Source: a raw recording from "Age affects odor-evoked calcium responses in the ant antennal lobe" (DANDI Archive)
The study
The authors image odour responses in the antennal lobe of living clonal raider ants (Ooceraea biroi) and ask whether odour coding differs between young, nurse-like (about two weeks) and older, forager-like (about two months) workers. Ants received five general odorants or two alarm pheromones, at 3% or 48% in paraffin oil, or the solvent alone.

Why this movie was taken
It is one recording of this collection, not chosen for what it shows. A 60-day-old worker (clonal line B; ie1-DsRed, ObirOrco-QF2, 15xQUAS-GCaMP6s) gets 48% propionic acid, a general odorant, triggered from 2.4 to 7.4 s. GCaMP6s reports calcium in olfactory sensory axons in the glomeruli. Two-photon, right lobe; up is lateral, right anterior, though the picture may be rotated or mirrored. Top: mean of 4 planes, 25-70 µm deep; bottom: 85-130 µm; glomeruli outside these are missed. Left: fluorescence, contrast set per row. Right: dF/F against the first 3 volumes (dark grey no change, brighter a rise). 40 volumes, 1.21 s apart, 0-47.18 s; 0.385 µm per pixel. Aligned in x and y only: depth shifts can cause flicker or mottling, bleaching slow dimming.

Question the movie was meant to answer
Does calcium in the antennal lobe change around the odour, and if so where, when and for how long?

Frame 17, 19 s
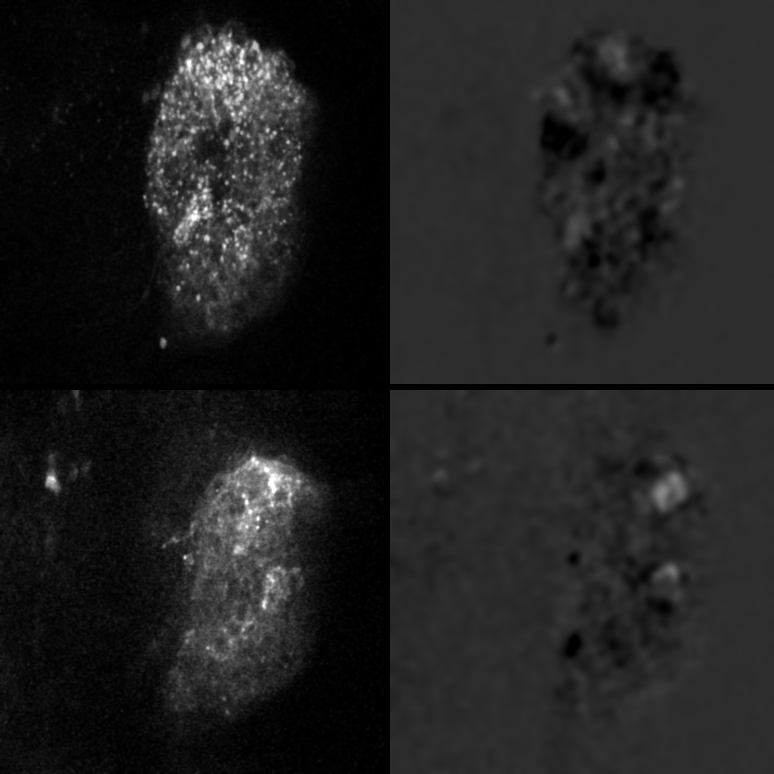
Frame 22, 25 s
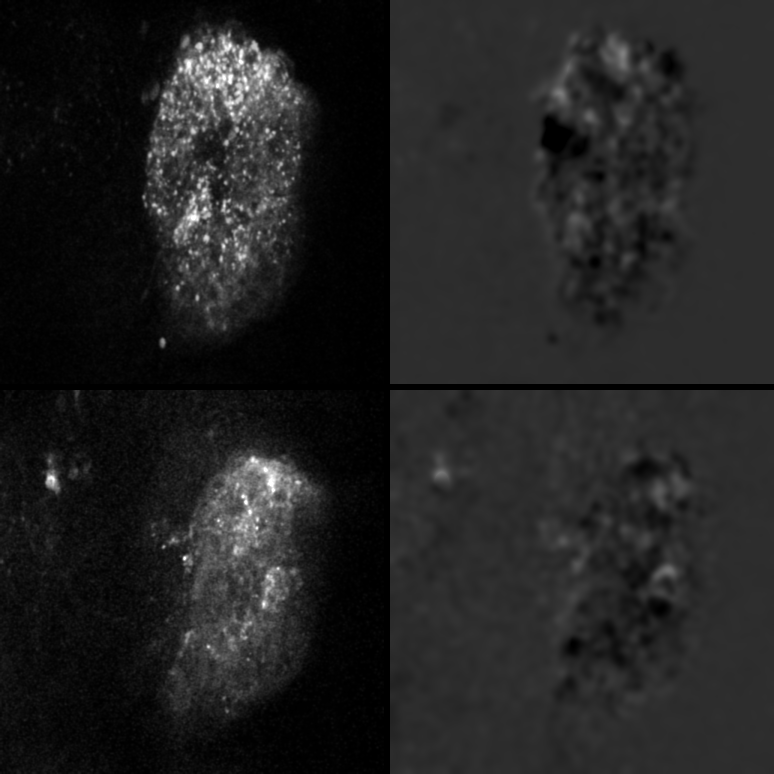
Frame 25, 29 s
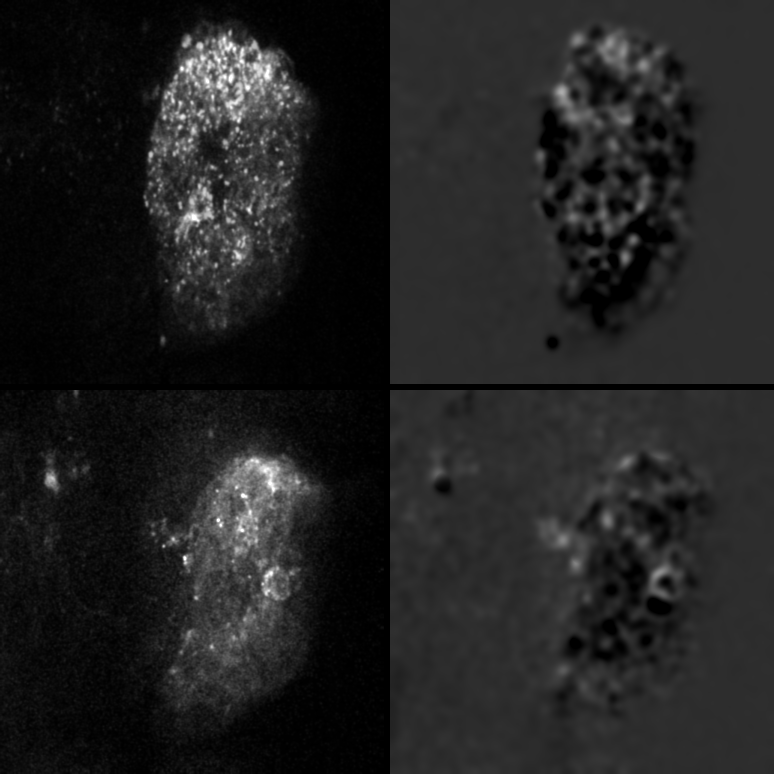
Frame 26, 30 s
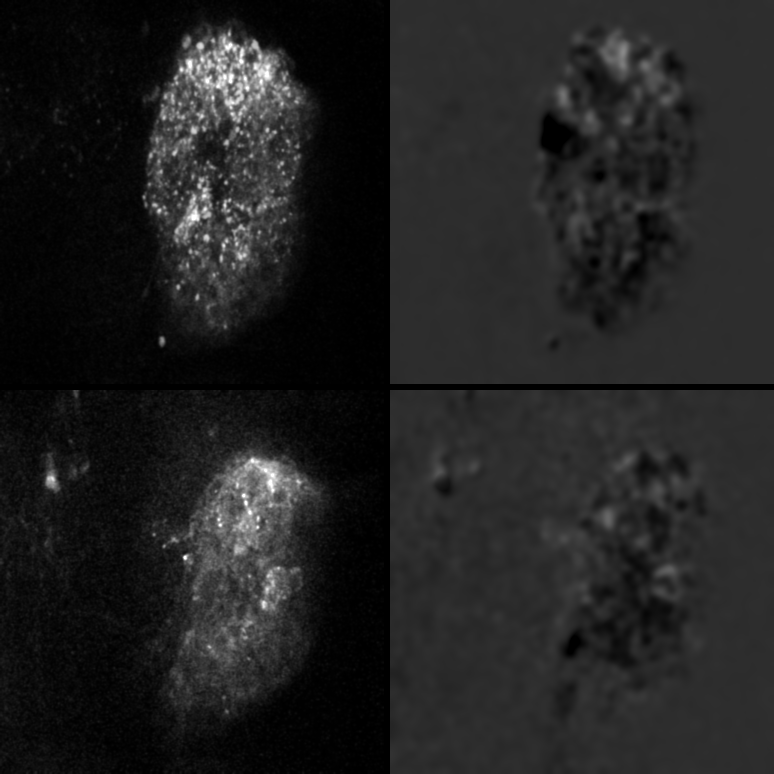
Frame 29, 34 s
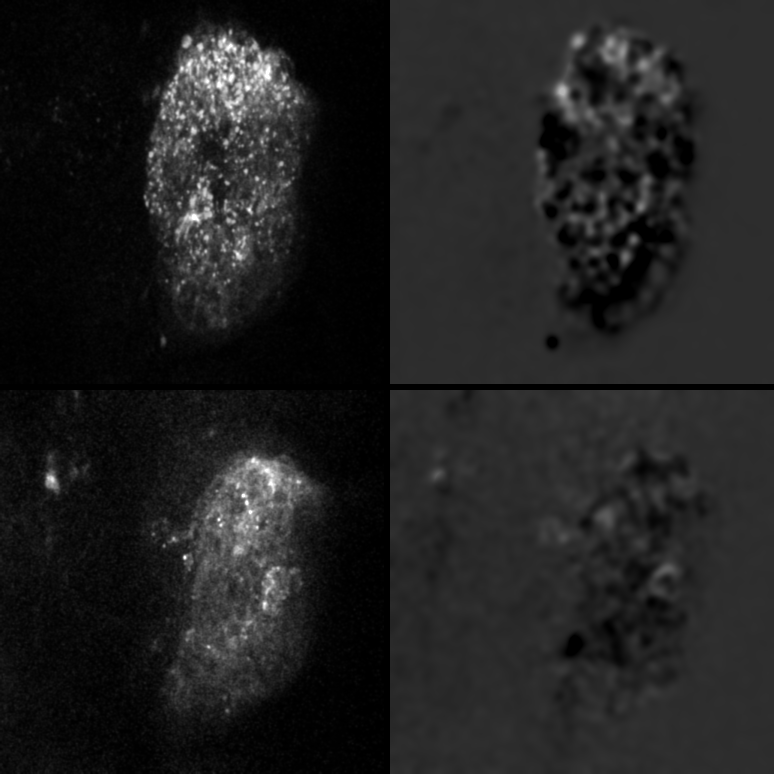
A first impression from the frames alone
Shallow lateral glomeruli rise late and stay bright after the odour, the anterior-lateral ones after first dimming. Seen: anterior-lateral patches dim from about 10 s, recover by about 25 s, then go above baseline. A lateral-tip patch brightens from about 17-19 s. From 35 to 47 s two or three compact, glomerulus-sized patches stay bright, about 20-35% above baseline by the notes, through both calm and mottled volumes. They begin after the direct deep response has passed its peak. The notes report a near repeat in a second propionic acid trial and none with 3-hexanone. Known: insect sensory axons can show inhibitory and after-odour responses. Inference: release from suppression, a slow after-response or lifted presynaptic inhibition in a subset of Orco axons. A repeatable local tissue displacement remains possible.

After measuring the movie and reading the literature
An ant smell-centre patch brightens long after odour
In three recordings from two older clonal raider ants, five seconds of strong propionic acid was followed by one patch of the smell centre dimming by about a fifth and then, from about 25 seconds on, rising to about 30% above its starting level until the recording ended; a third ant showed the dimming but only a weak rise.

Sensory axons usually report an odour by a prompt calcium rise. In this older ant, 48% propionic acid did that in a deep anterior-lateral glomerulus, up from 6 s and at its peak near 9.7 s. In the shallow planes above, a glomerulus-sized patch did something slower. It dimmed to -21% at 16.9 s, recrossed baseline at 25.4 s and ended near +29%. A patch at the lateral tip rose without dimming.

What could not be tested comes first: there was no solvent movie, no calcium-insensitive label and no single planes. The picture averages four planes aligned only in x and y, so local depth movement could produce part of this.

The late rise is the firm part. Relative to the lobe it is +0.34 in the main movie, +0.35 in the same ant's repeat and +0.32 in ant B, above all 500 random discs in each. That is 3 of 4 old-ant propionic acid recordings and 2 of 3 ants. Ant C gives only +0.10, within the range of its discs. With 3-hexanone, one trial in the first ant, there is no late rise.

The dimming is less firm. It is in 4 of 4 recordings, but nearly half is shared with the lobe, and in the main movie 13% of discs dip as far. In ants B and C no disc does. In the main movie and repeat its lowest point falls where the image texture is worst.

Evidence for movement: in ant B fine texture inside the patch falls to 0.66 while the rest of the lobe keeps 0.87, and in the main movie shallow and deep signals move in opposite directions. Evidence against: texture is mostly kept in the main movie and repeat, the amounts do not balance between depths, and ant B's deep planes rise too. Place and timing recur in three recordings. I put real calcium at about 75%.

The young ant at 3% dims and returns only to baseline; its lobe bleaches and was not registered, so it settles nothing about age or dose.

Mechanism is untested. The dip does not scale with the nearest deep responder, weakly against lateral inhibition from it. Suppression of the patch's own neurons with overshoot, network inhibition, delayed excitation and two overlapping glomeruli all remain.

The source paper, the nearest opened, notes very small propionic acid dips in two other-named glomeruli of young ants; its text gives no late rise, and its peak window falls while this patch is dim. Figures and supplements could not be seen. Inhibition and after-odour activity are known in fly receptor neurons. What is left as new is the late, lasting rise at one recurring place in the ant.

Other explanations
1. Local depth displacement, averaged over four planes and aligned only in x,y (about 17%). For: in ant B fine texture inside A falls to 0.66 while the rest of the lobe keeps 0.87; in the main movie shallow and deep change in opposite directions in both phases (dip -213 shallow, +73 deep; late +385, -64); the dip in main and repeat coincides with poor texture. Against: texture mostly kept in main and repeat; amounts do not balance; ant B's deep planes rise late too (+69 with +493 shallow); repeat's deep planes barely change in the dip (-11 vs -236); same place and timing in three recordings, absent with 3-hexanone in the same ant.
2. Lobe-wide dimming (bleaching, depth) as the source of the dip: explains about 40-50% of it. It cannot explain the rise, as the lobe ends at or below baseline.
3. Acid changing axon pH and GCaMP brightness (about 5%). For: weak acid, pH-sensitive reporter (established knowledge). Against: confined to small patches (inference). Untested.
4. Valve, airflow or solvent (under 10%). Against: 3-hexanone under the same valves. Untested with solvent.
5. Two overlapping glomeruli, one dimming and one rising (about 30%, compatible with calcium). For: dip and late maps uncorrelated inside A (0.20, -0.19). Against: blind search finds pixels doing both.

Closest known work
PMC11265976 (opened), nearest: same recordings, reporter and odour; small propionic acid dips in G2/G3 of young ants. Left as new: a late, lasting rise above baseline in an anterior-lateral patch of old ants.
PMC5960692 (opened in part): fly receptor-neuron axon calcium; odour-specific activity continues after the odour and differs from the early response in ORNs and PNs. Same: after-odour pattern in sensory axons. Differs: fly; no dim-then-rise glomerulus in passages read.
PMC5676773 (abstract, passages searched): odours inhibit fly receptor neurons by lowering constitutive receptor activity. Same: suppression. Differs: electrophysiology; no text match for "rebound" or "offset".
PMC6581506 (opened in part): fly receptor axon calcium sustained on long timescales; GABA-B can reduce it. Differs: no dim-then-rise in passages read.
PMC4735300 (abstract only): prolonged tonic responses of a larval fly receptor; no suppression first.
PMC2841603 (abstract only): Camponotus antennal lobe imaging of 11 aliphatic odorants.
PMC13733831 (opened, short abstract text only): spontaneous activity in O. biroi pupal sensory neurons.

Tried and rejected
Depth shift as sole cause (calm volumes, texture, deep planes): made less likely, not excluded. Bleaching as the cause of the rise. Scaling of the dip with the nearest deep responder (no relation in four recordings). Calling the dip distinctive in the main movie: withdrawn after a check. Tip patch T as general: late +34% and +23% in the main ant, +5% in ant B and +1% in ant C, neither registered to it. The combined swing test also put the young 3% movie and ant C beyond all 400 discs, so it is less specific than testing the phases apart. Small patch 3 follows the mottling. A dark posterior-lateral patch was not followed up. A check failed; a check was out of searches.

